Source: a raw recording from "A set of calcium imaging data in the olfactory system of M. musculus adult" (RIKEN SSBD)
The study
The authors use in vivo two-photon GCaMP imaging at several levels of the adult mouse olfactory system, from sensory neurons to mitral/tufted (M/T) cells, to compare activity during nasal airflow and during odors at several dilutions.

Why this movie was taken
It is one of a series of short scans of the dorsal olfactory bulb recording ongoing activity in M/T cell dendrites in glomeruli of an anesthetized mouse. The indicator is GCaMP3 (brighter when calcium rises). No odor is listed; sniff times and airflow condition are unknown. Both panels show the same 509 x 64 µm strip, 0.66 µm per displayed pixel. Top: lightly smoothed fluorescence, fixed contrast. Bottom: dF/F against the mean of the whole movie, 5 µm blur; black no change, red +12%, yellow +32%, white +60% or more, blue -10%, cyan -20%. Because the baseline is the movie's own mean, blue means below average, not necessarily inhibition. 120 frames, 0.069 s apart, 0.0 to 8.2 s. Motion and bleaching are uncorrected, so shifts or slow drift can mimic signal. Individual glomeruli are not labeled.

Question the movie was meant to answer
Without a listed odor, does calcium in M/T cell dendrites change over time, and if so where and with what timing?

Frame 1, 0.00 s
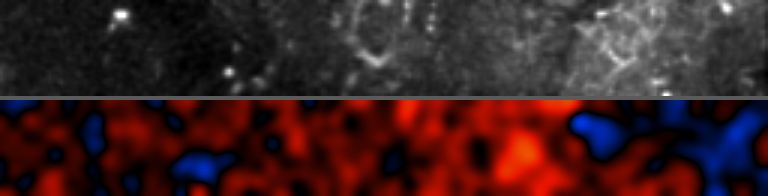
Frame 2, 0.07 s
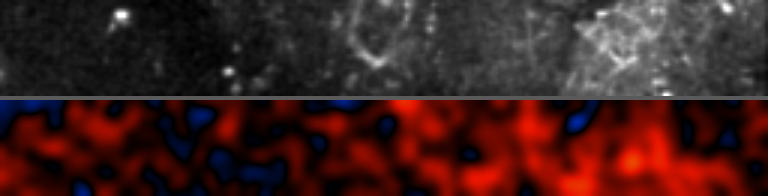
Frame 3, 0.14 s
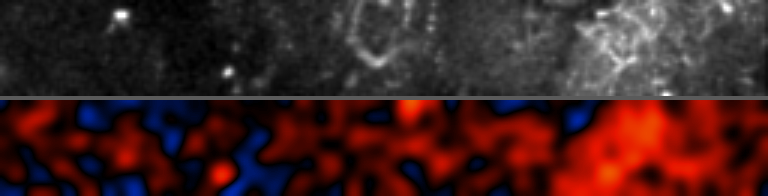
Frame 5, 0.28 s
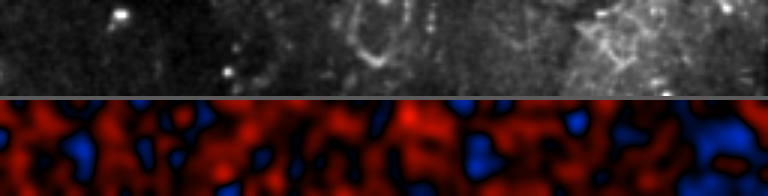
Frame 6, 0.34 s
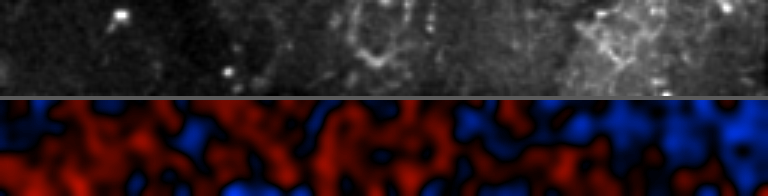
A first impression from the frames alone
One pulse is cut off along a scan-line edge, possibly too abruptly for GCaMP3 decay. Seen: at 0.90 s the upper half of the tuft and of the tissue beyond is strongly raised, while the lower half is near its mean. The boundary is nearly straight and parallel to the scan lines, and crosses both structures. Inference: if lines are scanned from top to bottom over most of the 69 ms frame, this is an edge in time, with the signal falling within roughly 10-20 ms despite the 5 µm blur. Indicator unbinding, with a decay of a few hundred milliseconds, should not fall that fast. A step in tissue depth or collected light would, although the neuropil does not show an equal step. This is evidence against a purely calcium origin for at least this pulse, and the summary does not weigh it.

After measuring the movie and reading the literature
A sharp edge in one pulse, probably noise
One of 23 brightenings in a mouse olfactory bulb is cut by a straight edge that is really in the pixels, but comparable edges turn up in 2 of 15 comparison strips and the pulses on average fall smoothly, so noise is likelier than a flaw in the calcium signal, though a brief technical jolt is not excluded.

What cannot be tested comes first: nothing in this file records tissue depth or collected light, so whether a tiny jolt struck during one pulse stays open.

A patch at the right end of the strip, probably a mitral/tufted dendritic tuft and the tissue beyond, brightens 2.8 times a second with no odor listed. The reader noticed one pulse, at 0.90 s, cut along a scan line, and argued that GCaMP3 cannot dim that fast.

The cut is in the pixels. At native line 17 of frame 14 fluorescence drops by 10.8% of baseline, in tuft and beyond alike. It is the only fall of 10% or more in 23 cycles; four cycles reach 8%. Two premises hold. Lines run top to bottom over about 53 of the 69 ms (phase 0.76 +/- 0.05 of full frame), so the edge lies in time. And GCaMP3 releases calcium with a 131 ms half-time at body temperature (PMC4630588).

What is not shown is that this edge needs a non-calcium cause. It was picked from 120 frames. Falls of comparable z-score occur in 2 of 15 other windows of the same width, and steps of either sign in 4 of 15. Simulations with measured noise produce such a fall somewhere in 5-12% of movies. The display's smoothing joins adjacent lines (correlation 0.75), which can turn noise into bands. A smooth decay of 80-300 ms fits the pulse better than a pure step. Averaged over about 23 cycles, the signal falls smoothly over roughly 190 ms; averaging would hide one rare event.

The evidence against noise is real. The edge spans all four blocks of the region, and by its weakest block no fall in the 15 windows beats it, though one nearly does (1.77 against 1.78). Its coincidence in tuft and beyond appears in 2.5% of shuffles. A step added at the chosen line improves the fit by chi2 about 10, and nearby neuropil dips too. On the other side, the left and middle of the strip show no clear step (2.7%, z 1.3), and in-plane shift is small. I therefore put noise at about 75% and a brief technical event at about 18%.

For the rhythm as a whole, fixed bright spots modulate less than tissue around them, and the rest of the strip barely oscillates, which argues against a common light artefact but not fully against depth movement. Respiration-locked baseline signals in these cells are published (PMC7378796; PMC3610170). That this rhythm is breathing is inferred. The source paper could not be read. Nothing new about the bulb remains.

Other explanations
1. One brief depth, light or detector event (about 18%). For: breadth and tuft/beyond coincidence; neuropil also falls, at line 18 (9.7%, z 2.7), against the reader's statement that it shows no equal step. Against: columns 0-185 together give only 2.7% (z 1.3) and columns 96-144 about 0, so no whole-line gain step; estimated in-plane shift in frames 12-16 is at most about 0.12 native pixel (known 0.3-0.5 pixel shifts were recovered). Depth untested.
2. All the pulses are motion or light artefact (about 3%). Against: modulation is 6.2% in three 16-column blocks from column 192 and 4.0% in the last, at most 1.7% elsewhere; three bright spots in the same area modulate less (1.3, 2.0, 4.2%), disfavouring a common light change. For: some rhythm-locked motion exists (full frame dx 0.028, dy 0.003 pixel; lower right dy 0.035).
3. A genuine calcium fall in 10-20 ms (about 2%). GCaMP3 dissociation half-time is 131 ms at 37 C, in vitro.
4. Fixed spatial boundary (about 1%): no comparable edge recurs at that line.
5. Faint display contribution: the smoothing of the display helps noise look like bands (residual correlation between adjacent lines 0.75); included in the best explanation.

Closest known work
Nearest: PMC7378796 (opened): sniff-locked baseline calcium in tufted and mitral cells of anesthetized mice, GCaMP6f. Same ordinary rhythm; differs in measuring breathing and correcting motion; no scan-edge analysis in the passages read. Nothing biological is left as new here.
PMC4630588 (opened): GCaMP3 off-rate 5.3 per s at 37 C, half-time 131 ms; supports the reader's kinetic premise; not bulb imaging.
PMC3610170 (opened): respiration-modulated GCaMP2 mitral/tufted signals, argued not to be hemodynamic or motion; slower anesthetized breathing (0.79 Hz).
PMC13116878 (opened): cites airflow-driven glomerular signals from Iwata et al. 2017; different indicator (Twitch-2B).
Searches on line timing within a raster frame (titles and openings only) returned nothing on this effect; that raster lines are taken at different times is established knowledge.

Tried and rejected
An earlier draft leaned on two control edges; tested block by block they were mostly local, so I replaced them by 15 systematic windows and lowered the noise probability from 85% to 75%. The same test corrected my earlier count that no other movie exceeds z 4: movie 31 does. The first motion script failed on a library argument and was replaced by least-squares registration with known-shift controls. A 7-line dip did not improve the fit (120.7 against 121.4). Sensitivity: an injected 10% step averages 8.5% and passes 9% in only 41% of cases, against 0.07% of real positions, so isolated sharp steps could be missed elsewhere. Phase ratios outside rhythmic areas (such as 2.25 +/- 20) were ignored.
Could processing have produced it? The straight band can be noise joined by the display's smoothing; whole-movie dF/F division cannot make a one-frame edge. Cycle averaging would hide a single sharp event, so it speaks only to the typical pulse.

